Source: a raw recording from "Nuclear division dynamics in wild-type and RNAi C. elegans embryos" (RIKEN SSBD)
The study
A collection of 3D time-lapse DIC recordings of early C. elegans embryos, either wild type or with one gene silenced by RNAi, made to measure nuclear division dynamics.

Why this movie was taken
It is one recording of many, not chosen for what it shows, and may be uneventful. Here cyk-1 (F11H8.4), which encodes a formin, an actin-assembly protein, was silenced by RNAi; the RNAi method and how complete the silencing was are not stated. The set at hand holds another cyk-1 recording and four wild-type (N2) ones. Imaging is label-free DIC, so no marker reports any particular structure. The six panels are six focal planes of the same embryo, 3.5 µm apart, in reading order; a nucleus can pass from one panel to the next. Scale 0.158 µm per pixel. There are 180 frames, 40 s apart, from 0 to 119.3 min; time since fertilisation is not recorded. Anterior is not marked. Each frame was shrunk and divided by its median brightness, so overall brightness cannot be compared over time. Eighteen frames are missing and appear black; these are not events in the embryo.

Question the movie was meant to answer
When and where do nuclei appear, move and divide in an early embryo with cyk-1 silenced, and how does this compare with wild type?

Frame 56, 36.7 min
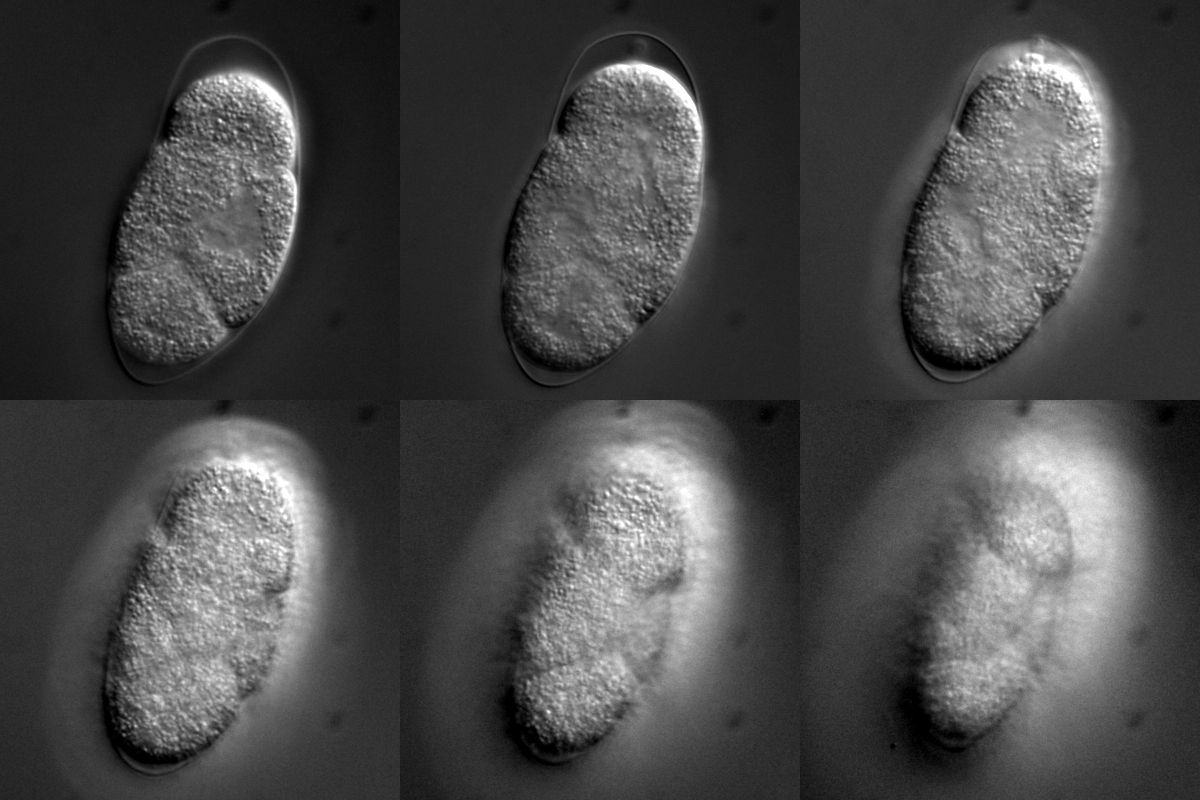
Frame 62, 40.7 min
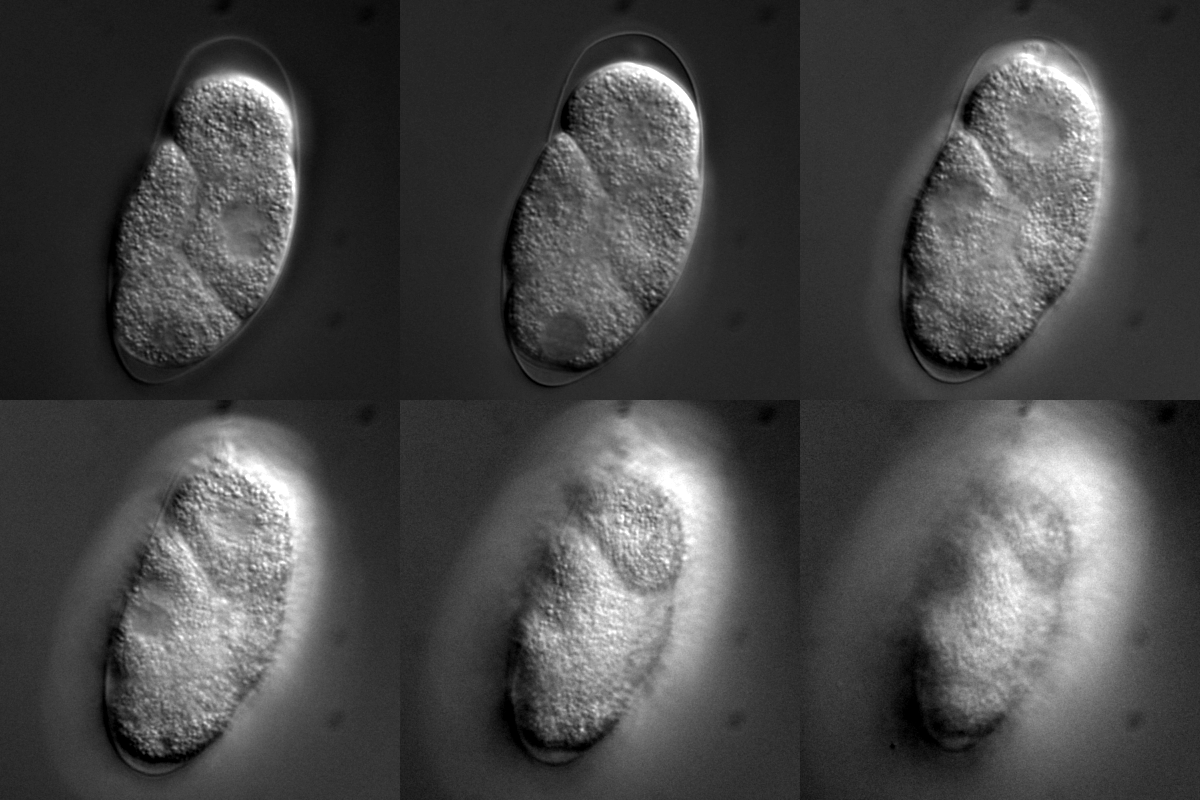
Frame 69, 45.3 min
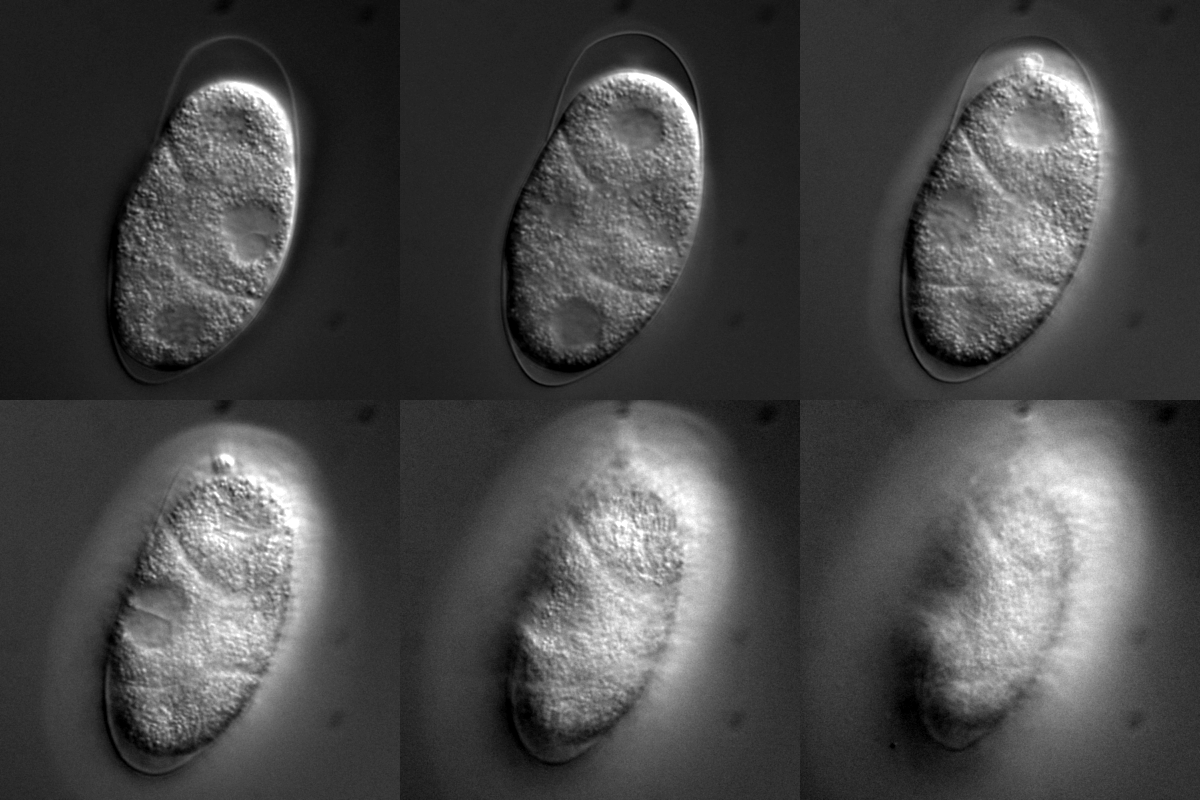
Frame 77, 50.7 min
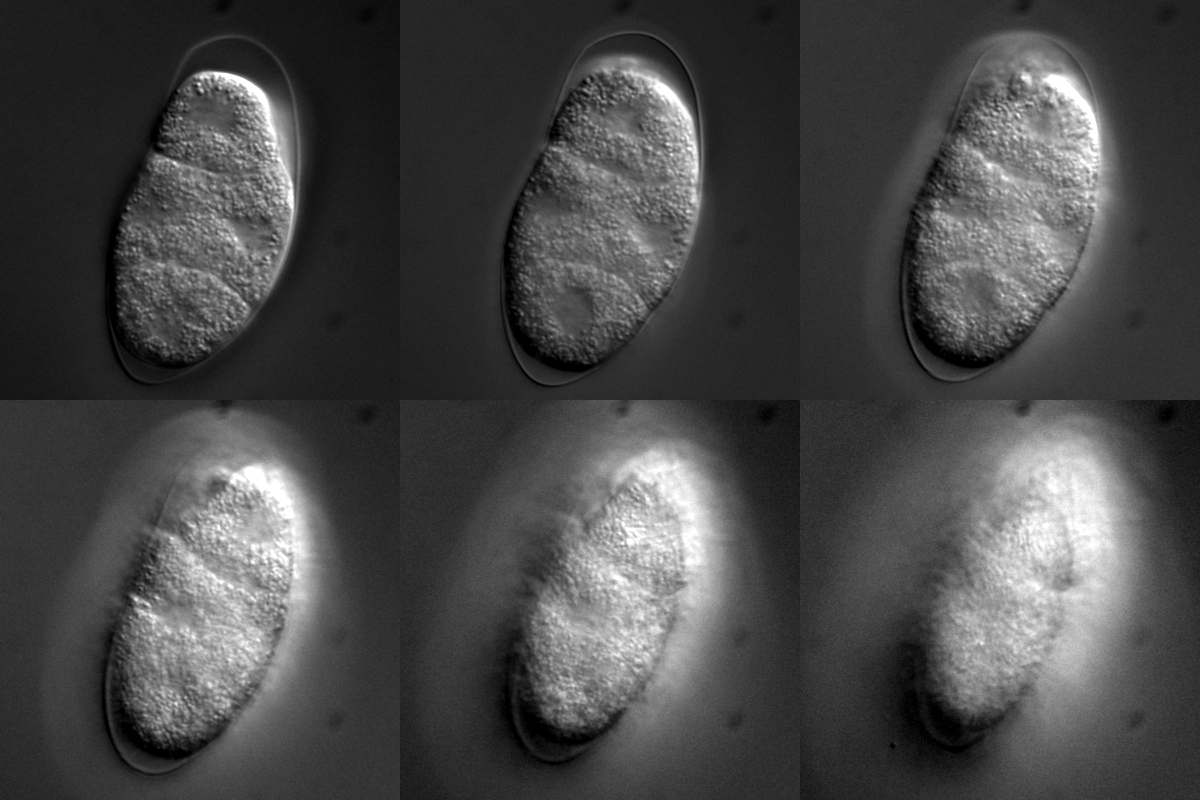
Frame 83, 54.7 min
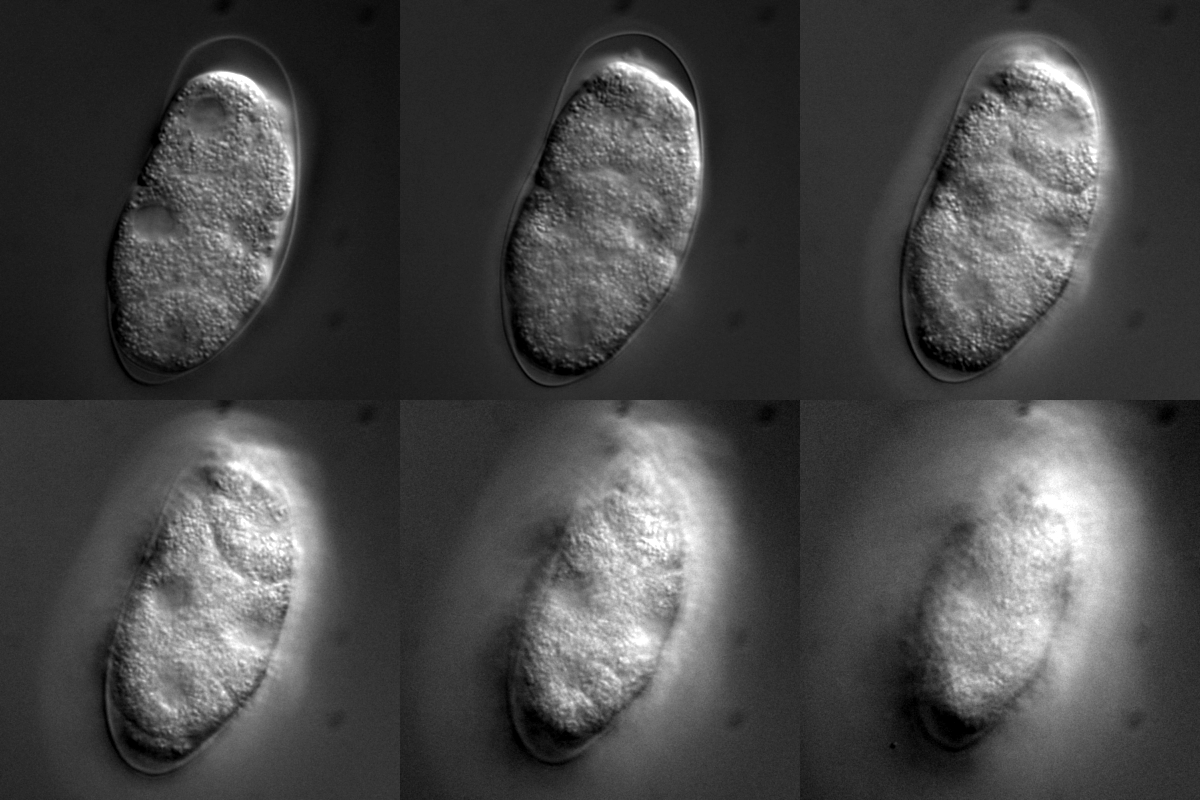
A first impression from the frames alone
Both mid-embryo nuclei look like twins divided by a straight septum, while the anterior and posterior nuclei are single. Frames show the mid-embryo nucleus near the deeper flank as two abutting discs with a straight shared edge from about 42 min, and a similar septum across the other by 44 min that lasts almost to breakdown. The pairing occurs only at the two middle sites. Inference: two nuclei and four centrosomes in one cytoplasm could form linked spindles, so that a middle pole receives chromosomes from two directions and builds two nuclei. That would make ploidy depend on position. Separately enclosed maternal and paternal chromosome sets, or a folded envelope, remain possible.

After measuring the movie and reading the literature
Twin nuclei mid-embryo after failed first division
In one worm embryo whose first cell division failed, the next division left a pair of touching nuclear bodies at each of two sites in the middle, while no such pair could be seen at either end; why is untested.

What could not be tested comes first. This is one embryo and one mitosis; DIC shows no chromosomes, centrosomes or envelopes directly; the other cyk-1 movie is no replicate, because its first division completed. The mechanism is untested. The claim that the end nuclei are single is limited: DIC shear hides septa at roughly 120-140 degrees, and the line filter reads granules outside the best-focus panel.

What is seen: the first furrow ingresses and relaxes, and two apparently single nuclei drift together in one cytoplasm and touch. The second mitosis gives nuclei at both ends and both flanks; furrows cut off the ends and leave the flank sites in a middle cell. Two of two flank sites look twinned. The left is two bodies with a sharp straight boundary. The right is a small disc against a larger one, with a septum nearly complete only by frame 72. Neither end shows a stable septum. The bodies are visible at about frames 56-60, before the reader's frame 64, which argues against a late fold.

In the best-focus panels both flank scores exceed both end scores in 6 of 6 frames from 67 to 72, though ranges overlap slightly across frames. In frames 62-66 this holds in 0 of 5, because the posterior nucleus, with faint vertical mottling, scores 0.13-0.17. That speaks against a strict ends-versus-middle rule, so I narrow the claim to frames 67-72. Wild type shows no twins in four of four movies, the fourth only coarsely viewed. No projection or averaging was involved, and shrinking would not create a persistent line.

The likeliest cause, at about even odds, is a linked four-pole array: flank poles face both old nuclei and build two, end poles face one. Axial stacking of the discs and granule-free zones joining sites at frames 49-53 fit, but do not show spindles. Rivals are unremoved envelopes in a shared spindle, chance grouping of missegregated chromosomes, and parental sets kept apart.

The nearest paper opened, PMC7544505, describes paired nuclei at the two-cell stage when the lamina persists between pronuclei; PMC9528162 describes multinucleate cells after multipolar division in cattle. What remains new is twins seen only at two middle sites after failed first cytokinesis, in one embryo. The dataset's own paper was not found and only open papers were searched. Marked histone, tubulin and lamin in several such embryos would settle it.

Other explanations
1. One flank-to-flank spindle carrying both nuclei's chromosomes behind unremoved envelopes, as in paired-nuclei embryos. For: the nuclei were juxtaposed; such pairing is known (PMC7544505, PMC8956289). Against: does not readily explain nuclei at both ends. About 0.18.
2. Scattered or lagging chromosomes grouped by chance into two bodies. For: right pair unequal, septum partial until late. Against: similar axial stacking at both flanks. About 0.14.
3. Maternal and paternal sets kept apart. For: the early line in the posterior nucleus could be a third septum. Against: first-mitosis nuclei looked single, and no wild-type pairs. About 0.10.
4. Folded envelope, optical overlap, or a centrosomal clear zone beside a nucleus. For: incomplete right septum. Against: stable left line, two bodies at re-formation. About 0.08.
5. DIC shear or focus hides septa in the end nuclei. Not excluded; it would remove the position claim without affecting the flank twins.

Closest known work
Nearest: PMC7544505 (opened, a check, passages). Same: two abutting nuclei per site, seen in DIC, when envelopes between juxtaposed nuclei persist. Different: parental pronuclei, first mitosis, lamin/PLK-1 perturbation, two-cell stage.
PMC8956289 (opened, a check, passages): same phenotype, dependent on cortical pulling and lamina stability.
PMC9528162 (opened, a check, passages): bovine zygotes with multipolar or private spindles yield multinucleated, mixed-ploidy blastomeres. Same logic; other organism and trigger.
PMC12426773 (opened, a check, passages): atx-2 embryos show cytokinesis failure and, listed separately, paired nuclei; not linked to position.
PMC11536048 (opened, a check, passages): cyk-1(ts) cytokinesis outcomes by cell type; no twin nuclei in the passages.
PMC1175842 (opened): method only.
Baruni et al. 2008 (binucleate C. elegans embryos) seen only as a reference in a check, not opened.
Left as new: twins seen only at the two middle sites of a second mitosis after failed first cytokinesis, in one embryo.

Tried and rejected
Automatic segmentation mostly returned background. First texture map saturated, replaced by a check. First right-site zoom was miscropped, redone in a check. Auto-centred line score separated the left twin but gave the right only 0.49-1.18, overlapping the posterior nucleus (0.51-1.15) and some controls (up to 0.99), because its disc missed the off-centre septum; replaced by fixed hand-placed ROIs, chosen after seeing the septa, so not blind. All-panel line score is granule-dominated out of focus. Post-third-mitosis counts did not separate the models. Nuclear size not used.
Artefact check: no projection or averaging across panels or time; panels are single planes viewed separately. Shrinking could blur but not create a line persisting over about 8 frames. Dividing by median brightness is uniform. Left twin overlaps in depth, so some overlap is possible. Frames 64-75 are present; frame 76 is missing.

